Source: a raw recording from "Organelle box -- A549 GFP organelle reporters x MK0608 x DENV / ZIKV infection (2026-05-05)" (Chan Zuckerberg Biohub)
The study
Live A549 human lung adenocarcinoma cells carry one GFP organelle marker and one mCherry virus reporter. Wells combine MK-0608, an inhibitor of viral genome replication, or its solvent DMSO with no infection or with dengue (DENV) or Zika virus (ZIKV), matched to the reporter.

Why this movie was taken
It is one field of well D3, uninfected and given 30 uM MK-0608; uninfected DMSO fields (well D2) are the vehicle comparison. Top left: GFP-G3BP1, a stress granule marker. Top right: label-free phase, one plane. Bottom left: mCherry pAL40, a DENV infection sensor; from general knowledge, such sensors sit in the endoplasmic reticulum and move into the nucleus when viral protease cuts them. Bottom right: merge, GFP green, mCherry magenta. Spinning-disk confocal, 0.353 µm per pixel, 4 frames at 0, 6, 12 and 18 h after the first; drug timing is not given. GFP is a maximum projection that may miss part of the cells' depth. Gamma is 0.7, bright parts can saturate, and bleaching, drift and focus are uncorrected. Cells can move, divide or detach unseen between frames.

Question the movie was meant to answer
Without virus but with MK-0608, how are G3BP1 and the sensor distributed, and do they or the cells change over 18 h?

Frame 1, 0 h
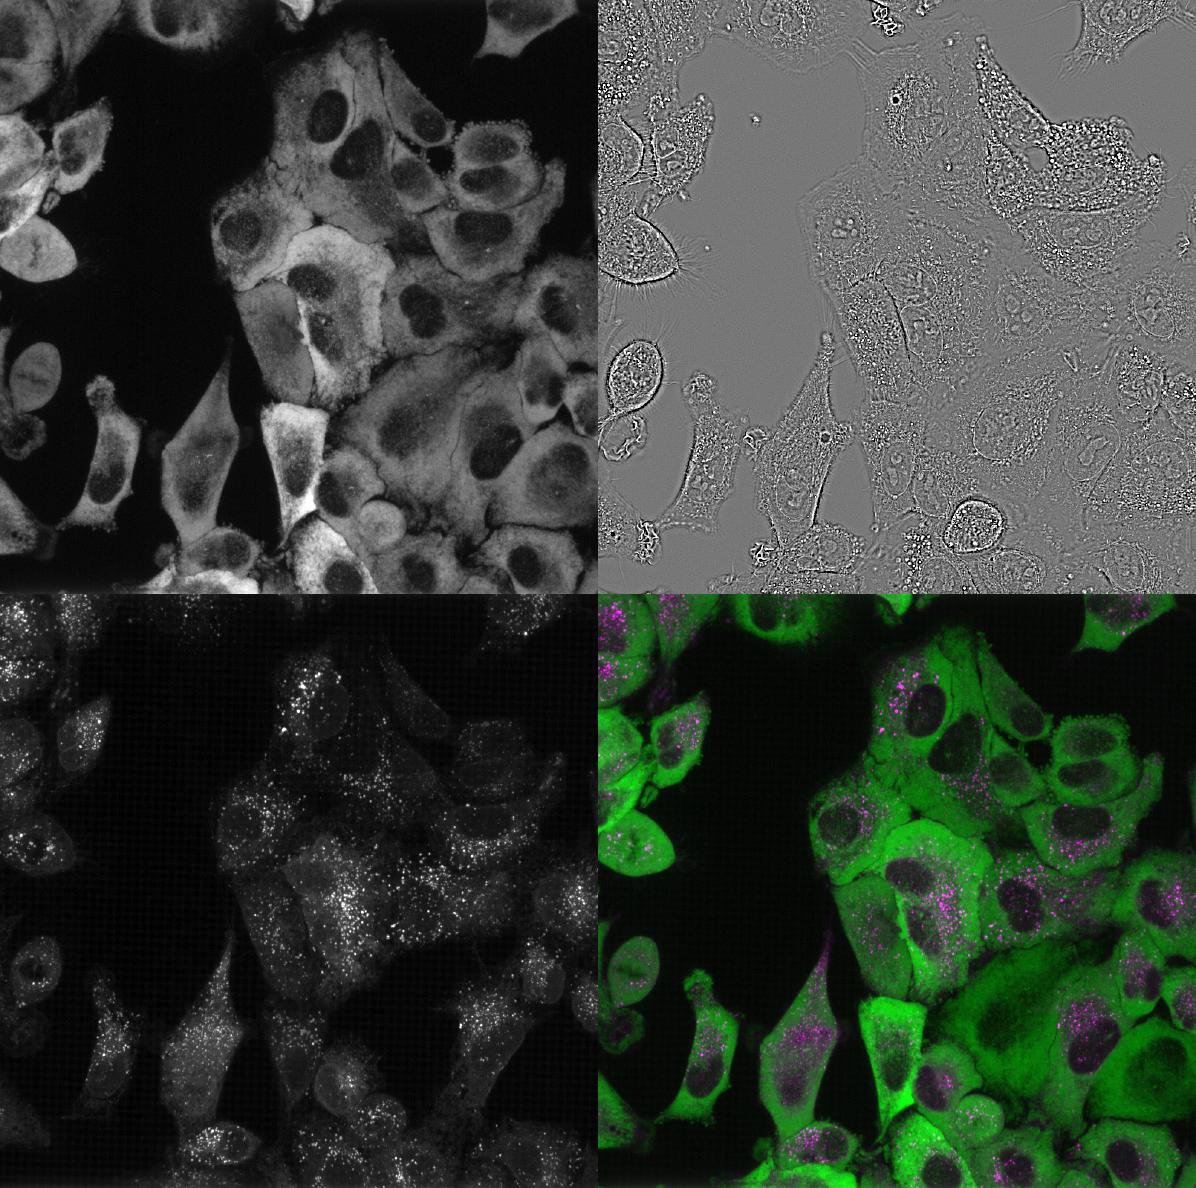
These A549 lung epithelial cells are unstressed by the G3BP1 readout, and several are dividing. G3BP1 is an RNA-binding protein that, in other work, condenses with RNA into stress granules after stress-induced translational arrest (PMC10871250). Here it fills the cytoplasm smoothly and is largely excluded from interphase nuclei; the few faint specks are too sparse to call a granule response. Its level varies widely between neighbours, probably reflecting expression and cell thickness.

The DENV sensor should stay outside the nucleus without viral protease, and nuclei are indeed mostly dark. Yet it shows cytoplasmic puncta, often clustered beside the nucleus, rather than only a fine ER network. These may be aggregates or lysosomes, since mCherry resists acid quenching (PMC3931630); no marker here distinguishes them. Some cells carry almost no sensor.

Two rounded cells at the left have a dark bar across their G3BP1, as expected where a metaphase plate excludes it, and phase shows retraction fibres still anchoring them. A third cell, pressed against the large strongly expressing cell, has G3BP1 throughout and no nuclear outline in phase, so it has probably broken down its nuclear envelope too. Another refractile, rounded cell sits near the lower edge.

Nuclear irregularity is already present: the large cell holds two nuclei outlined in phase, and a neighbour has a bilobed nucleus. Vehicle fields contain lobed and multinucleate cells at this time as well. MK-0608 is a nucleoside analogue aimed at viral RNA polymerase; with no virus present, any change would reflect host effects, culture ageing or imaging.

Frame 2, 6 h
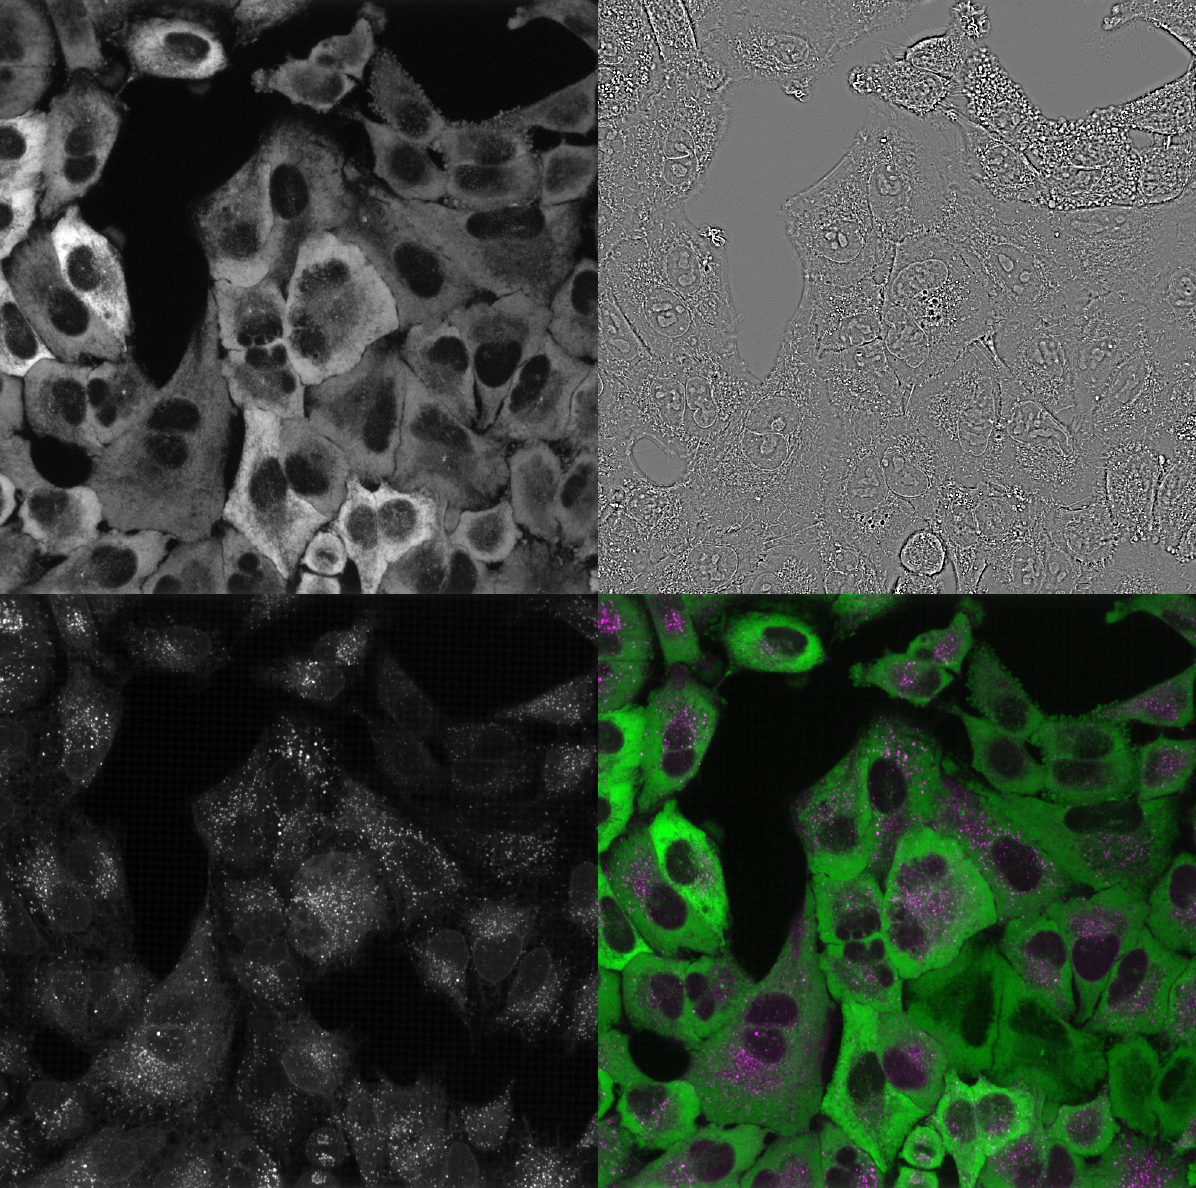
The A549 cells keep spreading and multiplying without virus, turning scattered islands into a more continuous epithelial sheet. Bare substrate has fallen from roughly a quarter of the field to about an eighth, leaving a narrow channel at the left and a clearing at the upper right. The two metaphase-like cells are no longer rounded; spread interphase cells occupy that area, so they probably completed division, although six hours hides the event itself.

Where the cell without a nuclear outline lay against the large strongly expressing cell, two smaller neighbours now face each other across a new border, each with a lobed or fragmented nucleus. They are probably its daughters, and their nuclei may have reformed irregularly after poor chromosome segregation. Near the lower edge, two touching rounded cells with small nuclear voids and compact clusters of sensor puncta also look newly divided.

The large cell still contains two nuclei, and another beside the channel appears binucleate. Vehicle fields include such cells, so this cannot be attributed to MK-0608.

G3BP1 remains dispersed in the cytoplasm, so no stress granule response is apparent. The sensor remains outside nuclei, with faint nuclear rims in some cells supporting an ER pool. Its puncta are somewhat dimmer, which may reflect turnover, bleaching or focus.

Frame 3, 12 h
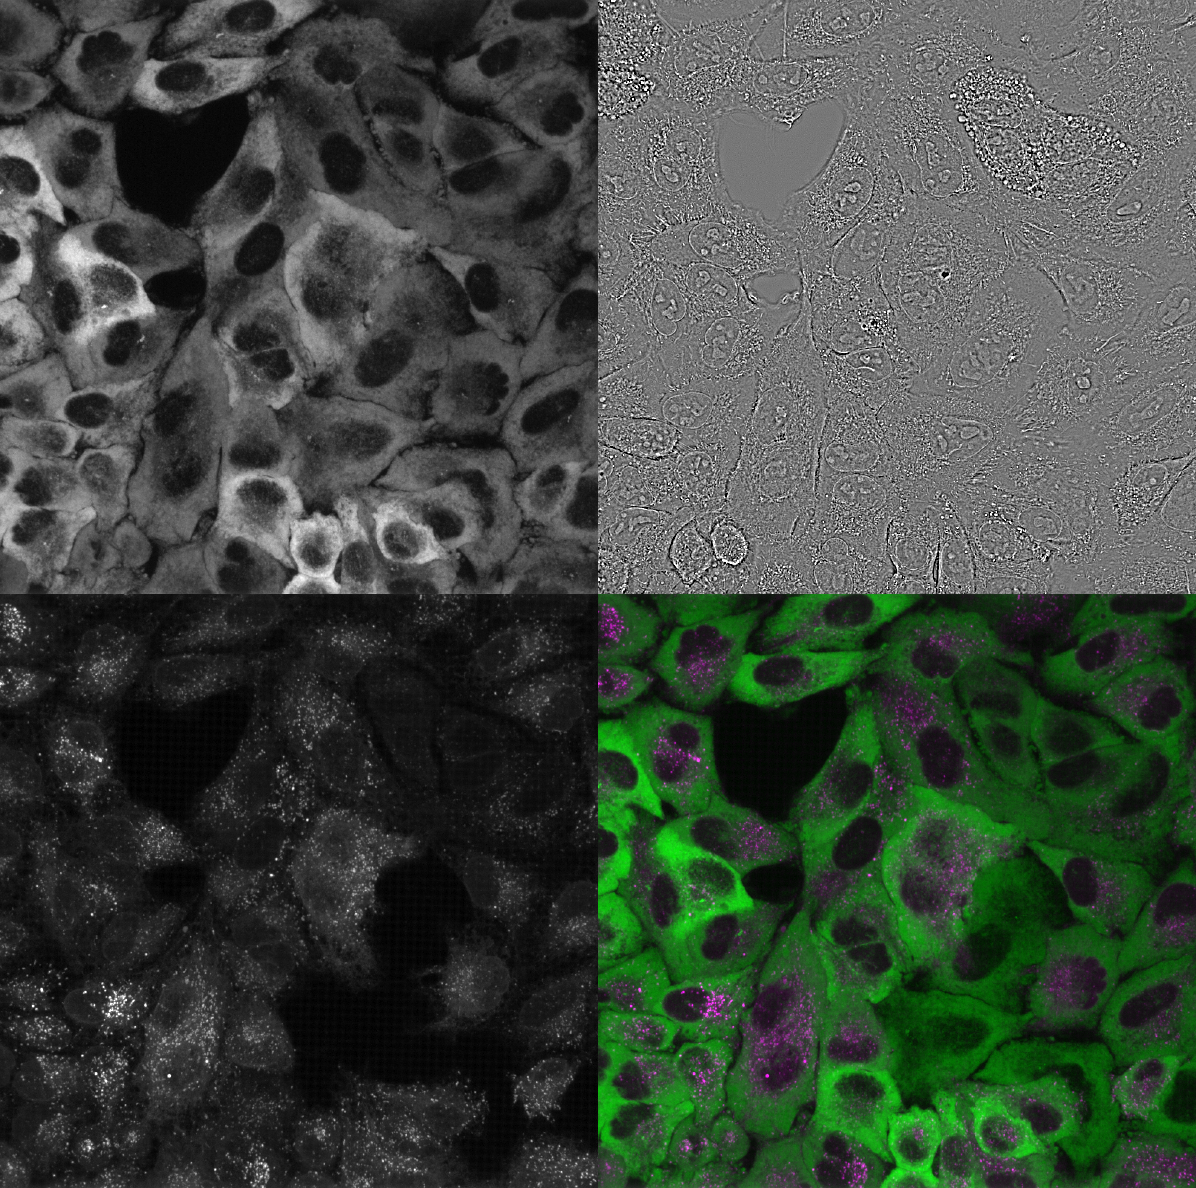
The uninfected A549 cells are sealing the epithelial sheet: they have closed the upper right clearing, and cells from both banks now meet across the left channel, leaving one larger gap and a small one below it, together only about 2% of the field. Migration and spreading probably do most of this, with growth contributing. In the overlapping neighbour field, one very broad, thin cell with faint G3BP1 and many bright sensor puncta has spread across much of the former clearing. A touching pair of rounded cells at the lower left may be new daughters, though their division was not captured.

The neighbours with lobed nuclei remain paired, and both binucleate cells persist; one has elongated, its nuclei farther apart. Other lobed nuclei, including one right of the sensor-poor patch, show that nuclear irregularity is widespread. Vehicle fields contain such nuclei too, so their presence alone does not implicate the drug.

G3BP1 stays dispersed, so crowding has not triggered a visible stress granule response. A few cells carry one or a few bright specks beside the nucleus, as some vehicle cells do, too few to read as a granule response. Sensor haze overlaps some nuclei without clear nuclear filling, plausibly from overlying ER. The sensor-poor patch has shifted and spread, probably because low-expressing cells moved and flattened. One lower-left cell has unusually bright juxtanuclear puncta.

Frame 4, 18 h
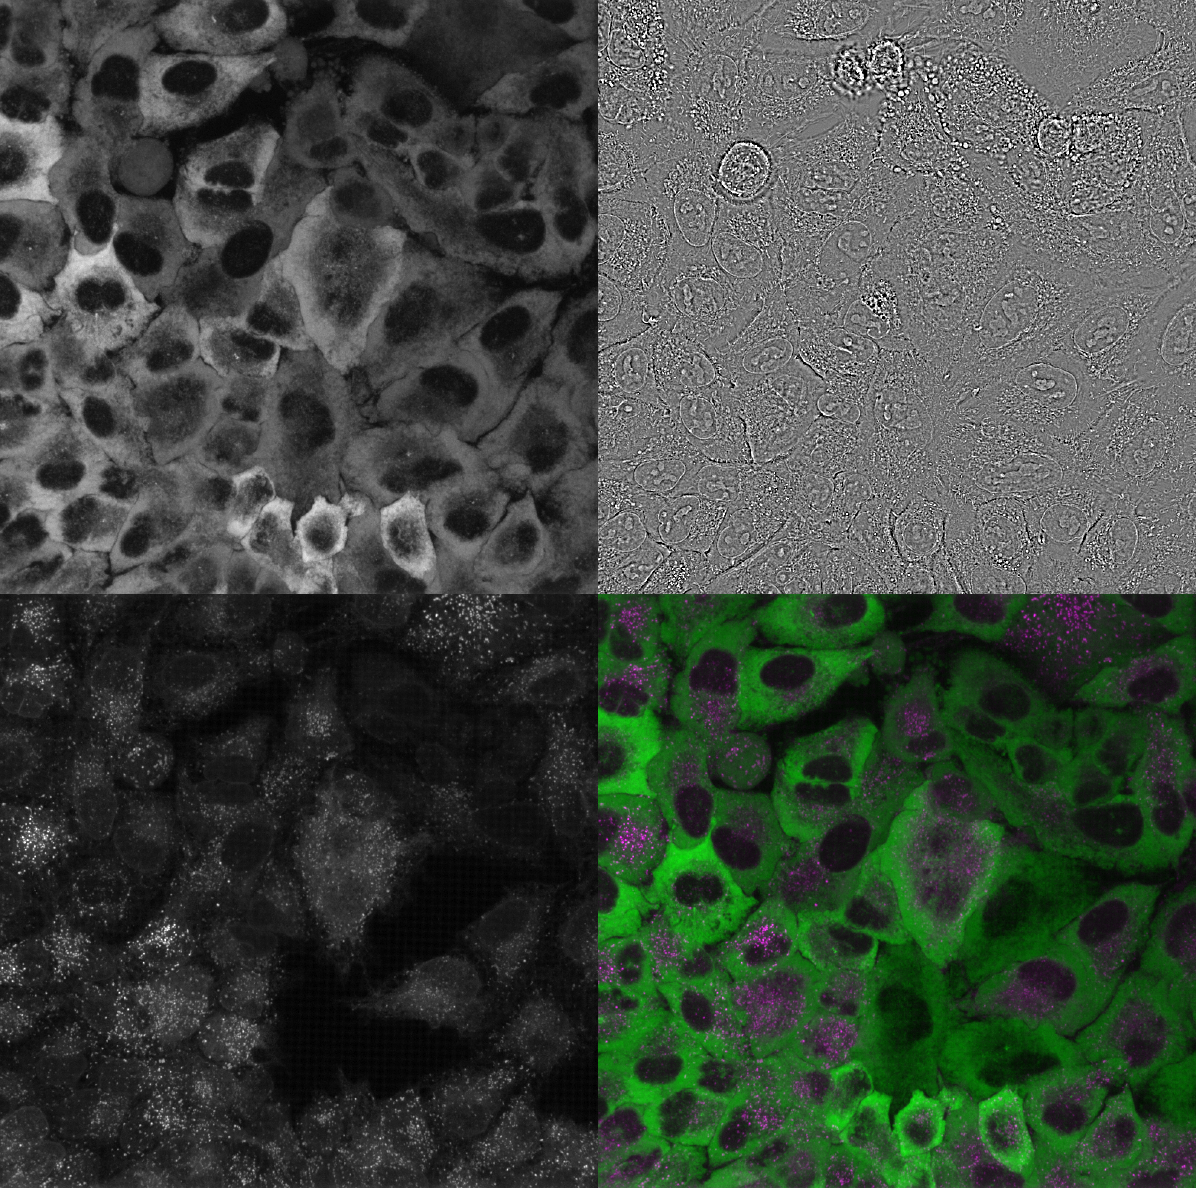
The uninfected A549 cells have nearly completed the sheet, closing both left-hand gaps and leaving only narrow clefts near the top. Proliferation still contributes: a cell on the right bank of the former gap has probably divided, because two nuclei now face each other across a thin G3BP1-containing strip. Among the coarsely granular cells at the upper right, two small touching rounded cells, each with a small nuclear void, may also be new daughters. The touching rounded pair at the lower left is gone, probably flattened into the sheet.

A round cell sits in the closed gap with G3BP1 throughout and no clear nuclear void. It may be in mitosis after nuclear envelope breakdown, but no metaphase plate is visible, so it could be detaching or dying. Near the top, coarse refractile bodies lie beside a G3BP1-containing rounded body and scattered small globules, suggesting blebbing and perhaps some cell death.

A broad, thin cell covering the former upper right clearing has faint G3BP1 but many bright sensor puncta, so sensor amount does not follow G3BP1 amount. G3BP1 remains dispersed, and the sensor still does not fill nuclei, arguing against widespread stress granules or sensor activation at the sampled times. Lobed nuclei persist. The large bright cell's nuclei are blurred in G3BP1, but phase still shows two groups of nucleoli, so it probably remains binucleate.

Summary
Uninfected A549 cells in MK-0608 remained viable overall and built a nearly continuous epithelial sheet. Bare substrate fell from roughly 24% of the field at 0 h to 12% at 6 h, 2% at 12 h and almost none at 18 h. Migration and spreading probably did most of this, with division contributing. At 0 h two rounded cells had metaphase-like bars and a third cell lacked a nuclear outline; by 6 h two facing cells with lobed nuclei, probably its daughters, occupied the third cell's place. Touching rounded pairs at 6, 12 and 18 h and facing nuclei at 18 h suggest more divisions, although none was followed through. Refractile bodies with globules at 18 h suggest limited blebbing or cell loss.

G3BP1 stayed dispersed in the cytoplasm at every sampled time. In other work it condenses after stress-induced translational arrest (PMC10871250), so its dispersion argues against a sustained stress granule response. The DENV sensor stayed mainly outside nuclei, as expected without viral protease; a related ER-anchored reporter also gained no nuclear signal in uninfected U2OS cells (PMC9640912). It appeared as puncta, faint haze and some nuclear rims.

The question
Largely answered for this field. All four frames show diffuse cytoplasmic G3BP1 with only occasional bright specks, and a sensor that is mainly cytoplasmic and punctate without clear nuclear filling. Neither pattern switched over 18 h, although puncta became somewhat dimmer, and the sensor-poor patch shifted and spread. The cells themselves changed substantially, moving from islands to a near-complete sheet.

Three vehicle fields behaved similarly: diffuse G3BP1, punctate sensor, divisions, and bare substrate falling from about 30-37% to 0-6%. MK-0608 therefore caused no obvious slowing of gap closure, but starting density differed and each condition is one well, so a modest effect on growth is not excluded. Six-hour sampling could miss transient granules, and the projection could miss small or out-of-depth ones.

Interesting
1. Lobed or multiple nuclei are present from 0 h, in MK-0608 and vehicle fields alike, which favours a standing trait of this A549 line over a drug effect. The likely daughters with lobed nuclei at 6 h hint that chromosome missegregation renews it; that cause is a guess. Blinded counts in D2 and D3, with a DNA dye and imaging every few minutes, would test whether the drug changes the frequency.

2. Sensor amount is uncoupled from G3BP1: the sensor-poor patch has abundant G3BP1, while a broad thin cell at the upper right has faint G3BP1 and many bright puncta. The patch may be a reporter-silenced clone, and the puncta lysosomal mCherry, which resists acid quenching (PMC3931630), or aggregates. The variation is clear; the explanations are guesses. Lysosome and ER markers, reporter mRNA measurement and lineage tracking would help.

3. A cluster of upper right cells has coarse granular phase texture and little sensor. G3BP1 fills small bumps along their free edges, so at least part of the texture is probably surface blebs containing cytoplasm, though lipid droplets or lamellar bodies could add to it. A cluster with this texture is still visible at 18 h, and similar cells occur in a vehicle field, so the state is neither quickly lethal nor specific to MK-0608. Membrane, neutral lipid and death dyes with phase z-stacks would separate these.

